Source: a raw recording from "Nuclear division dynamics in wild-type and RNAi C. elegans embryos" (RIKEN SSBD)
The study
A collection of 3D time-lapse DIC recordings of early C. elegans embryos, either wild type or with one gene silenced by RNAi, made to measure nuclear division dynamics.

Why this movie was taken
It is one of the wild-type (N2) recordings, with no gene silenced; nobody chose it for what it shows, so it may be uneventful. Imaging is label-free DIC: there is no fluorescent marker, and contrast comes from optical differences within the embryo. The six panels are six focal planes of the same embryo, 3.5 µm apart, in reading order (top row left to right, then bottom row), so a nucleus can pass from one panel to the next; they are not six embryos. There are 180 frames, 40 s apart, from 0 to 119.3 min; time zero is the start of the recording, and time since fertilisation is not recorded. Scale is 0.158 µm per pixel. Anterior is not marked. Each frame was shrunk and divided by its median brightness, so overall brightness cannot be compared between frames. Nine frames are missing from this copy and appear black; these are not biological events. Material between or beyond the six planes is not sharply seen.

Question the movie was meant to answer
When and where do nuclei divide in an unperturbed early embryo, and how do they change in number, position and appearance over time?

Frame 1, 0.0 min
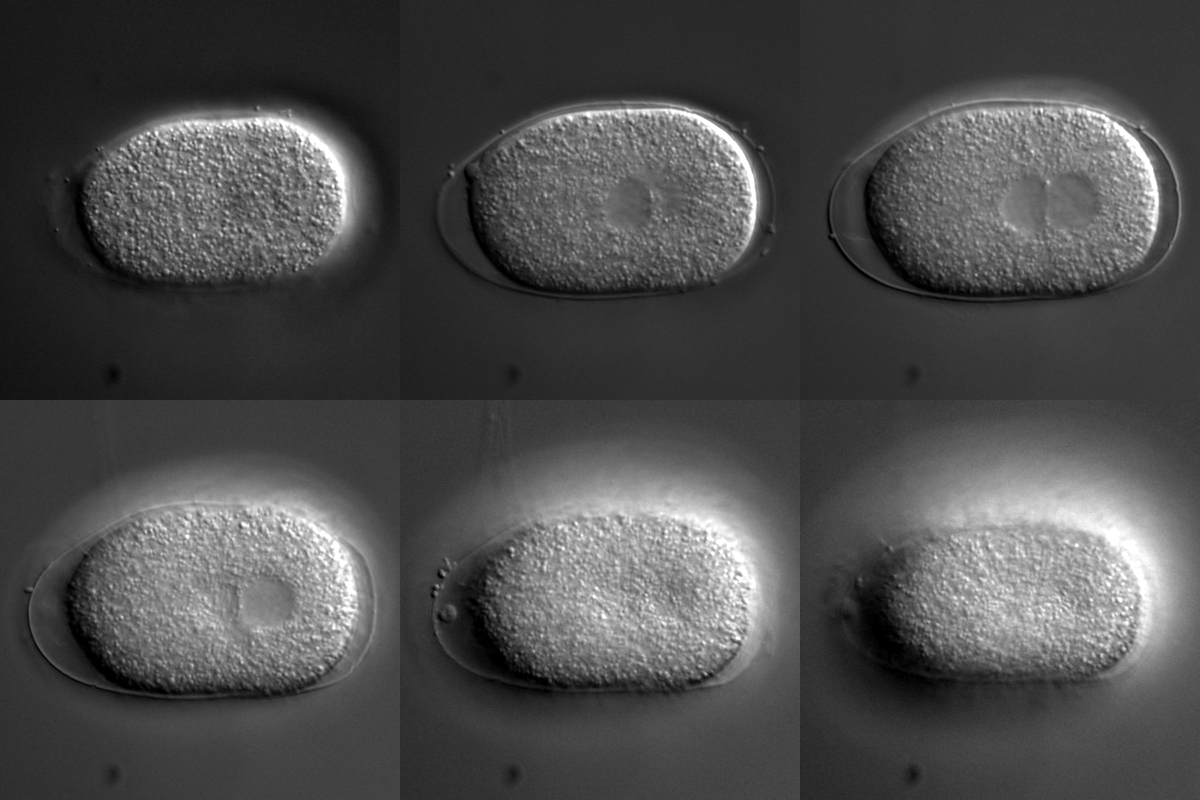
This is a one-cell C. elegans zygote inside its eggshell, caught after its two parental pronuclei have met and before first mitosis. Yolk granules and other organelles make the cytoplasm rough in DIC, whereas the pronuclei exclude them and appear as two smooth discs pressed together. One is sharpest in the second and third planes and the other in the third and fourth, so the pair is slightly tilted in depth. No furrow is present.

The pair lies off-centre. In wild-type zygotes the oocyte pronucleus migrates along sperm-derived microtubules to meet the sperm pronucleus in the posterior half, so the nearer end is probably posterior. A small body at the opposite end, likely a polar body, supports this. The disc toward the middle would then be maternal and the other paternal.

From other work, dynein pulling on microtubules should next centre and rotate the pronuclei and their centrosomes. The envelopes then break down, and the PAR-polarised cortex pulls the spindle posteriorly, giving a larger AB and a smaller P1. Later divisions are asynchronous, with AB leading. With no gene silenced, this recording provides a baseline for when and where nuclei vanish, reform and multiply.

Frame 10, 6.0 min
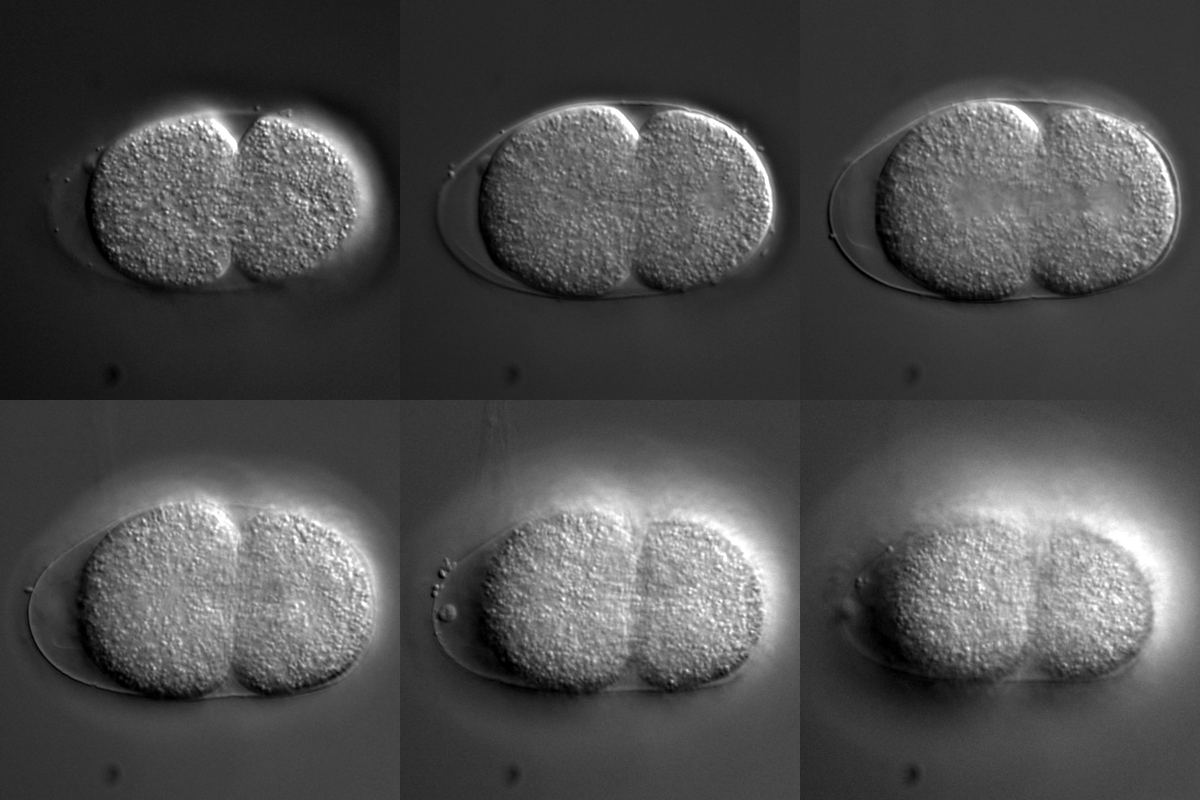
The zygote has completed most of its first mitosis and is cleaving into a larger and a smaller cell. By 1.3 min the pronuclei had centred and turned so that they stack in depth, one sharpest in the second plane and the other in the fourth. This fits rotation that brings the centrosomes, which sit at the pronuclear junction, onto the long axis. Their outlines faded between 2.0 and 2.7 min, as expected when the envelopes break down. By 3.3 min a granule-poor streak lay along the long axis, probably the forming spindle, still centred about half-way along the cell. By 4.7 min it had lengthened, so anaphase onset probably fell in between; the 4.0 min frame is missing.

At 5.3 min the furrow was a shallow notch, deeper on one side; 40 s later a boundary crosses every plane. An actomyosin ring probably drives this. Granule-poor zones in each half probably mark the spindle poles, and at 5.3 min the point midway between them lay about 58% of the way to the presumed posterior end. The spindle had therefore shifted off-centre before the furrow cut. In other work, PAR-dependent cortical pulling does this. A fibrous midzone lies between the poles, and no round daughter nuclei have reformed.

The smaller cell lies at the presumed posterior end, supporting AB and P1 identities.

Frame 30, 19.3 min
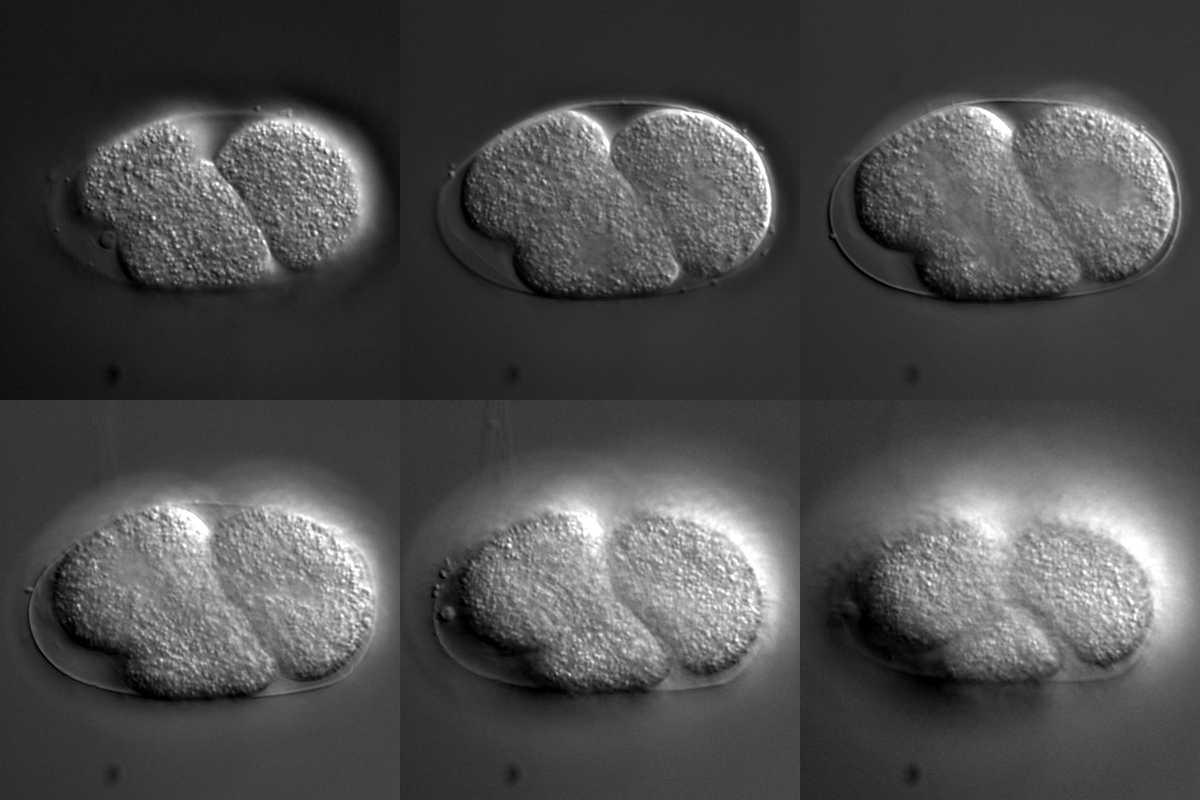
AB is now dividing ahead of P1, so the first division yielded sisters with different cell-cycle timing. Both reformed nuclei, smooth and round by 10.7 min, and AB's enlarged through 14.7 min. By 17.3 min AB's nucleus had lost its outline while P1's stayed sharp; by 19.3 min P1's had also given way to an elongated granule-poor zone, suggesting it has entered mitosis. In other work, AB's lead reflects PAR-dependent enrichment of mitotic activators such as PLK-1, plus a stronger checkpoint delay in P1.

AB has elongated obliquely and is cleaving, with a deep notch on its anterior side; its daughters look separate only in the deepest plane. Its spindle probably began crosswise and skewed as it lengthened within the confining eggshell. The daughter pressing posteriorly along P1 is probably the future ABp, marking dorsal, and P1 has been displaced toward the opposite side. P1's clear zone runs roughly along the long axis, consistent with a rotated spindle.

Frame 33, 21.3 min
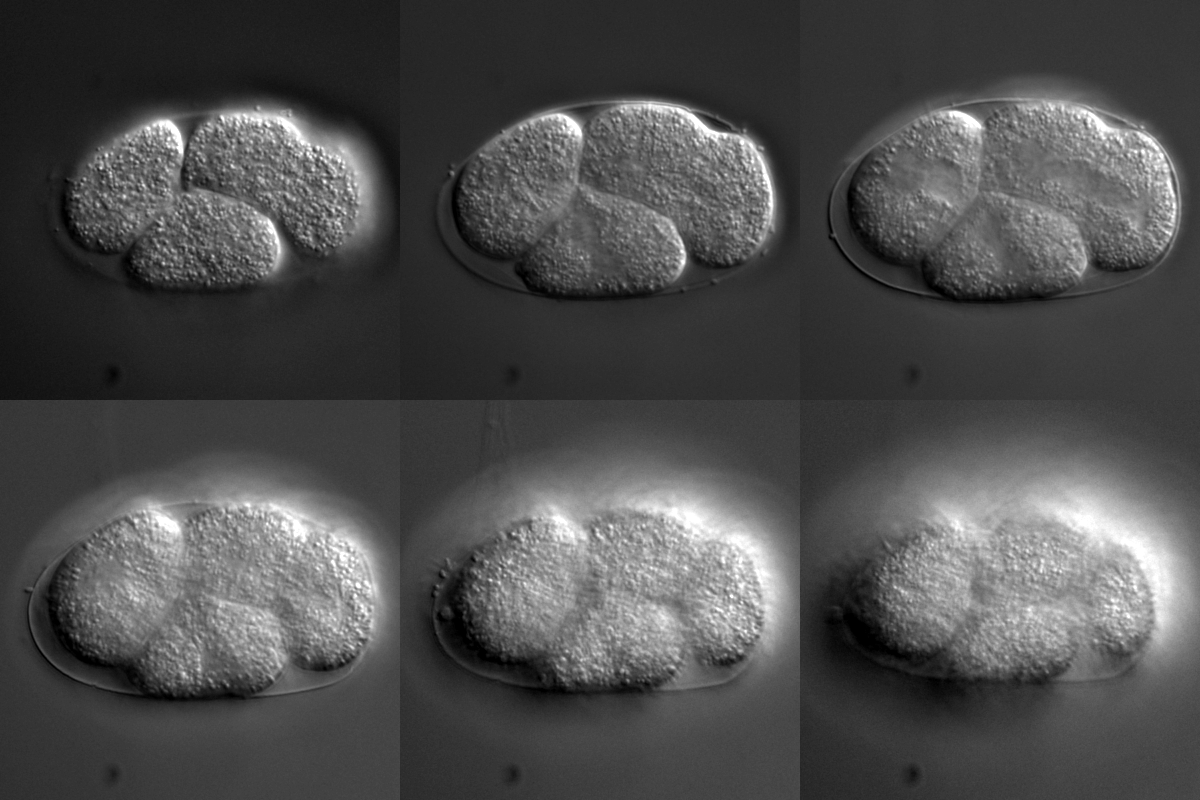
AB has finished cleaving and P1 has begun, about two minutes behind, so the embryo is passing from two cells to four. AB's furrow closed unevenly: its daughters were separate in the deeper planes by 20.0 min, while those nearer the first plane stayed joined longer. By 21.3 min a boundary between ABa and ABp runs through every plane. Granule-poor patches in both probably mark spindle remnants and reforming nuclei, though neither has a round outline yet.

P1 lengthened and bent around ABp, and its clear zone stretched into a curved band, consistent with anaphase spindle elongation inside a confining shell. A notch then appeared on its outer side, nearer the posterior end, between 20.7 and 21.3 min. This offset predicts a larger EMS and a smaller P2, probably through PAR-dependent spindle pulling.

P1's anterior part, the future EMS, now fits against both ABa and ABp, giving an early rhomboid arrangement. ABp's position supports the earlier dorsal assignment, with EMS ventral.

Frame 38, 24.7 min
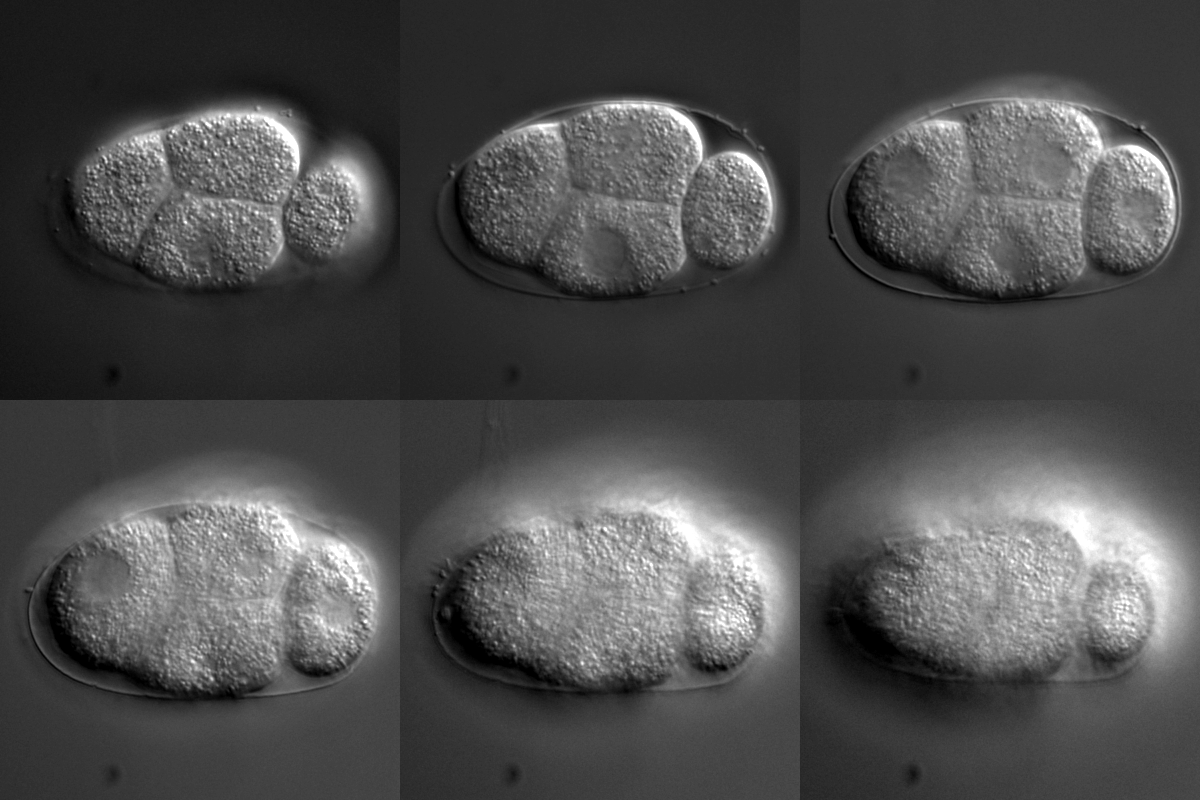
The embryo has reached the four-cell stage and entered interphase, with the AB daughters still ahead of the P1 daughters. P1's furrow cut through the first planes by 22.0 min and a boundary ran through the third plane by 22.7 min, leaving EMS larger than P2, as the offset furrow predicted. Nuclei reformed as smooth, granule-free areas, in ABp and ABa by about 22.7-23.3 min, then more clearly in EMS and P2 by 24.7 min. The EMS nucleus lies toward P2.

ABa, ABp and EMS then relaxed against one another: the outer notch between ABa and EMS shallowed, while P2 stayed compact with a deep cleft beside EMS. Falling cortical tension after cytokinesis, together with adhesion, probably drives this flattening.

EMS and ABp meet along a broad face that separates ABa from P2, completing the rhomboid. P2 now touches both. In other work, these contacts carry Notch signalling from P2 to ABp and Wnt signalling from P2 to EMS; neither signal is visible here.

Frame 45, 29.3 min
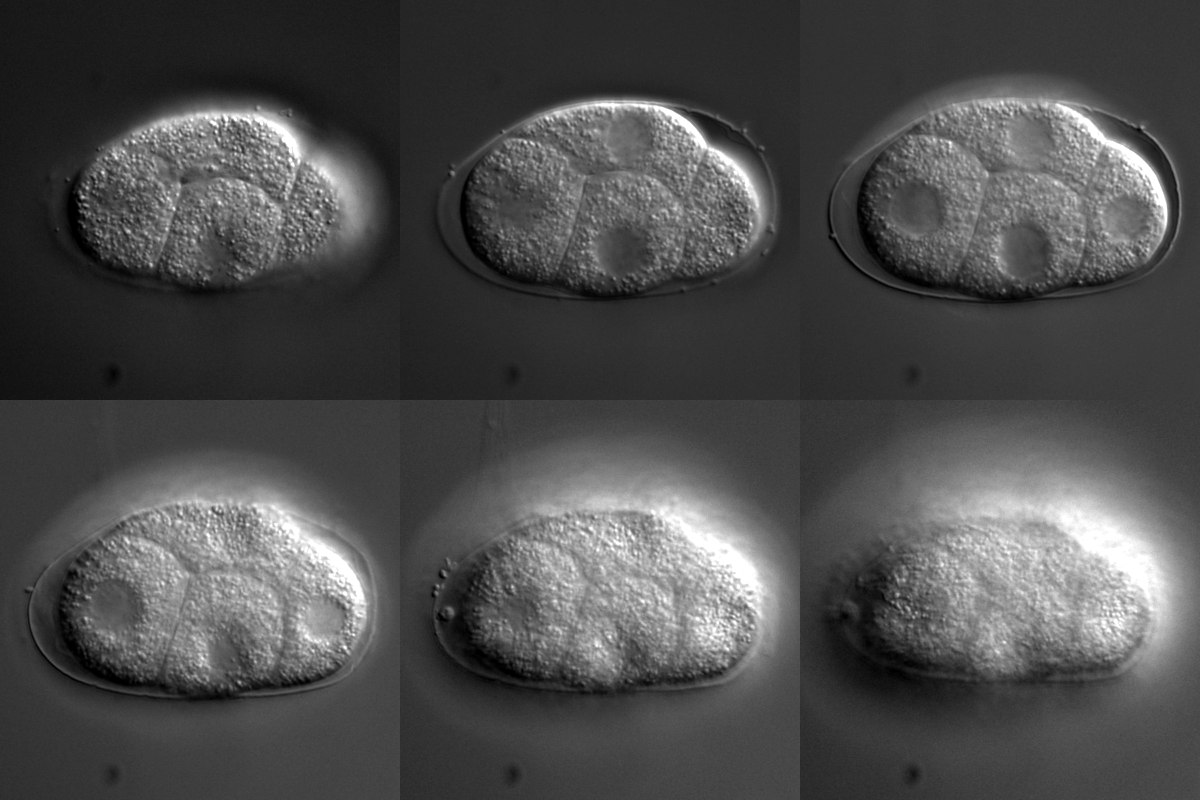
The four cells are in interphase, their nuclei swelling while the cells compact against one another. P2 changed most. At 24.7 min a deep outer cleft separated it from EMS, but by about 28 min it had flattened against EMS and ABp along broad faces and the cleft had nearly gone. Cadherin adhesion and relaxation of post-cytokinetic cortical tension probably drive this. The larger contacts would favour P2's signalling to both neighbours.

EMS is deforming most around the others: its straight face with ABp has become an arch as ABp domes into it, and it spreads anteriorly over the ventral side of ABa. The AB daughters are probably stiffer, or already rounding ahead of mitosis, while EMS is the softer cell that yields.

All four nuclei have become larger, rounder discs, consistent with import and chromatin decondensation. The EMS nucleus has the softest edge at 29.3 min, but it lies nearer the first planes than the others, so this is probably focus; no envelope breakdown or furrow is evident.

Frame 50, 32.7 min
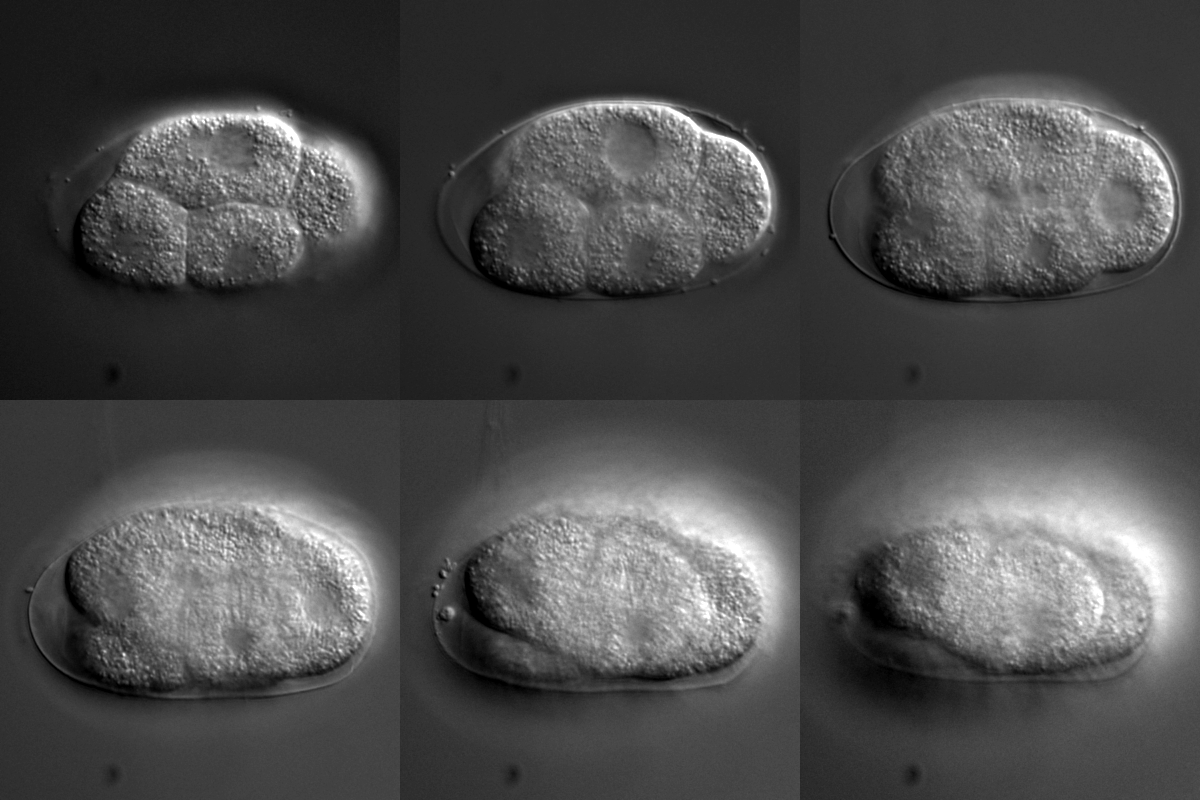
ABa and ABp are dividing together through the depth of the embryo, while EMS and P2 remain in interphase. The nuclei of ABa and of the domed ABp beside it softened between 30.0 and 30.7 min, then shrank to hazy granule-poor patches, consistent with envelope breakdown and spindle poles seen nearly end-on. The arched EMS and P2 kept sharp, round nuclei. The two AB sisters therefore share one clock and run ahead of both P1 daughters, as AB ran ahead of P1 one cycle earlier. ABp's doming into EMS at 29.3 min fits a cell already stiffening for mitosis.

From 32.0 min, ABa and ABp round up in the first planes while their bulk shifts ventrally in the deepest planes, so both cells now lie obliquely through depth. The EMS nucleus moves from the second and third planes into the first two, suggesting that the elongating cells push EMS aside and roll the embryo within its shell. An anterior notch in the fourth plane is probably ABa's furrow starting. In other work, chiral cortical flows skew these divisions to establish left-right asymmetry; handedness cannot be read here.

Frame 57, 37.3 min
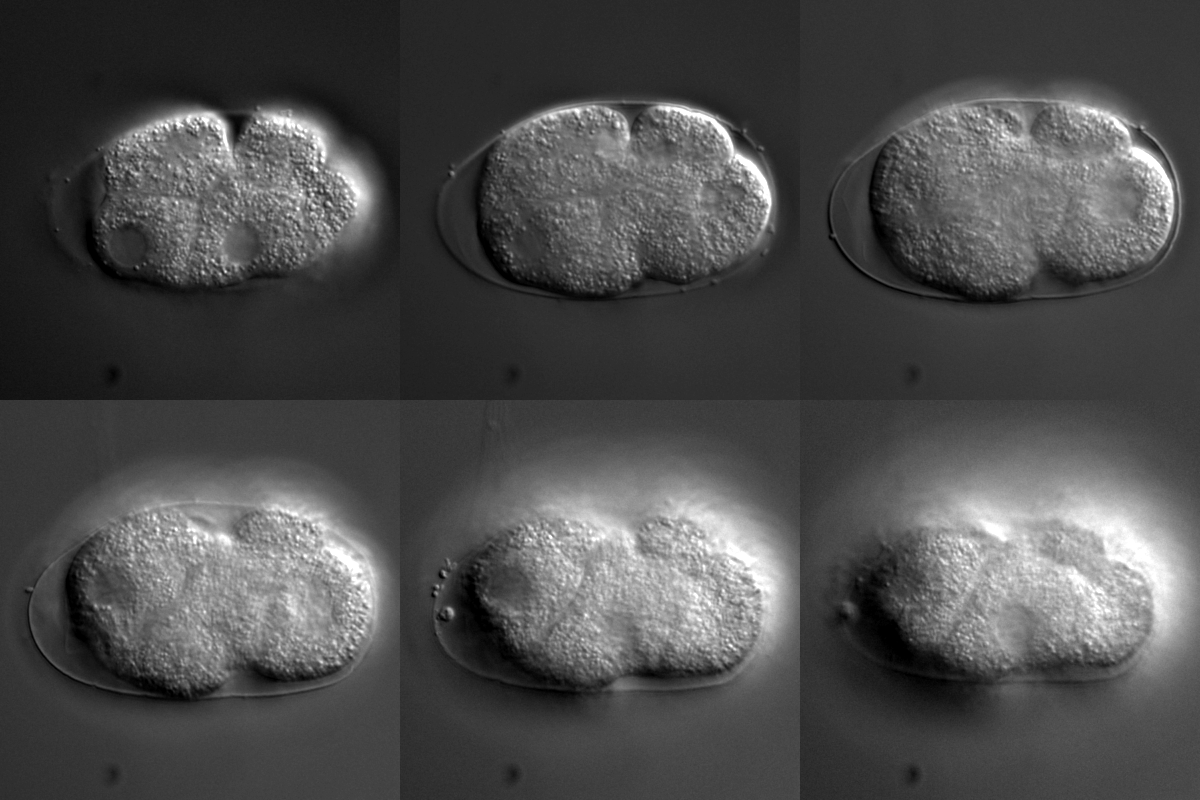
EMS is now cleaving while the four AB granddaughters are already back in interphase, so division is passing from the AB lineage to EMS. The notch between the near and deep AB daughters deepened by 34.0 min. Round nuclei are now clear in two daughters in the first plane, and fainter ones mark two more in the deepest planes, confirming that ABa and ABp divided through depth.

EMS lost its nuclear outline around 34.0-34.7 min. Its ventral surface dimpled by 36.0 min and, within 80 s, became a sharp cleft in the first three planes. Actomyosin probably drives this one-sided ingression, and separation through the whole depth is not evident. The furrow splits EMS along the anterior-posterior axis into future MS and E; in other work, P2's Wnt signal helps align this spindle and specify E, the posterior daughter.

P2 remains undivided, with a softer nuclear outline than at 36.7 min, so it may be entering mitosis. The order ABa and ABp, then EMS, then P2 agrees with the identities traced from the first two divisions.

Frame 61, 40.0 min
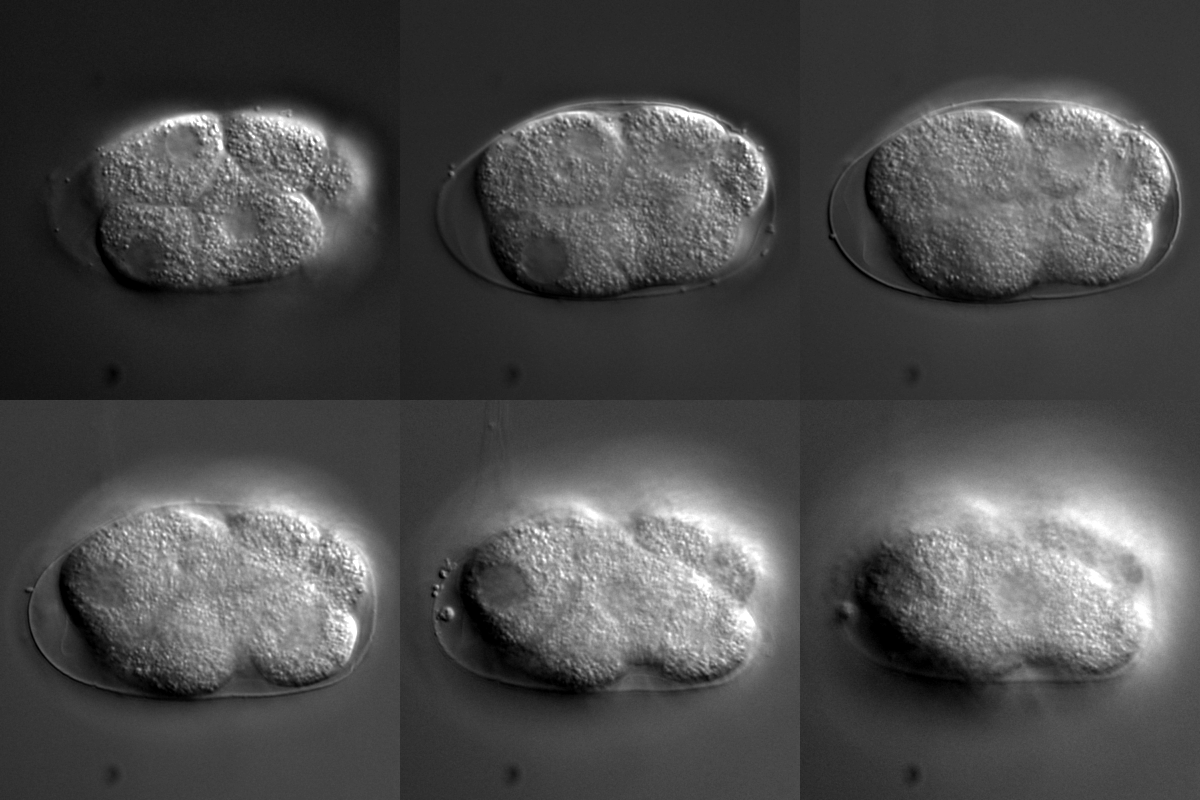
P2 has entered mitosis and is cleaving into its daughters, the last division needed to reach eight cells. Its soft nuclear disc disappears by about 38.7 min, and by 40.0 min a notch indents its posterior surface, most clearly in the third and fourth planes. A smaller portion lies ventrally against E, with a larger one dorsal, fitting future P3 and C. Separation through the whole depth is not yet clear. In other work, P2 reverses its PAR polarity, which keeps the germline daughter beside the gut precursor E.

MS and E are returning to interphase. Their deep ventral cleft shallows to a notch as they spread against each other, probably through adhesion and falling cortical tension. A round nucleus reforms in MS, and a smooth area in E's third plane probably marks its nucleus.

The AB granddaughters remain in interphase. The near anterior one's nucleus shifts toward the second plane as its disc sharpens, consistent with slight cell rearrangement, while the deep anterior nucleus stays crisp.

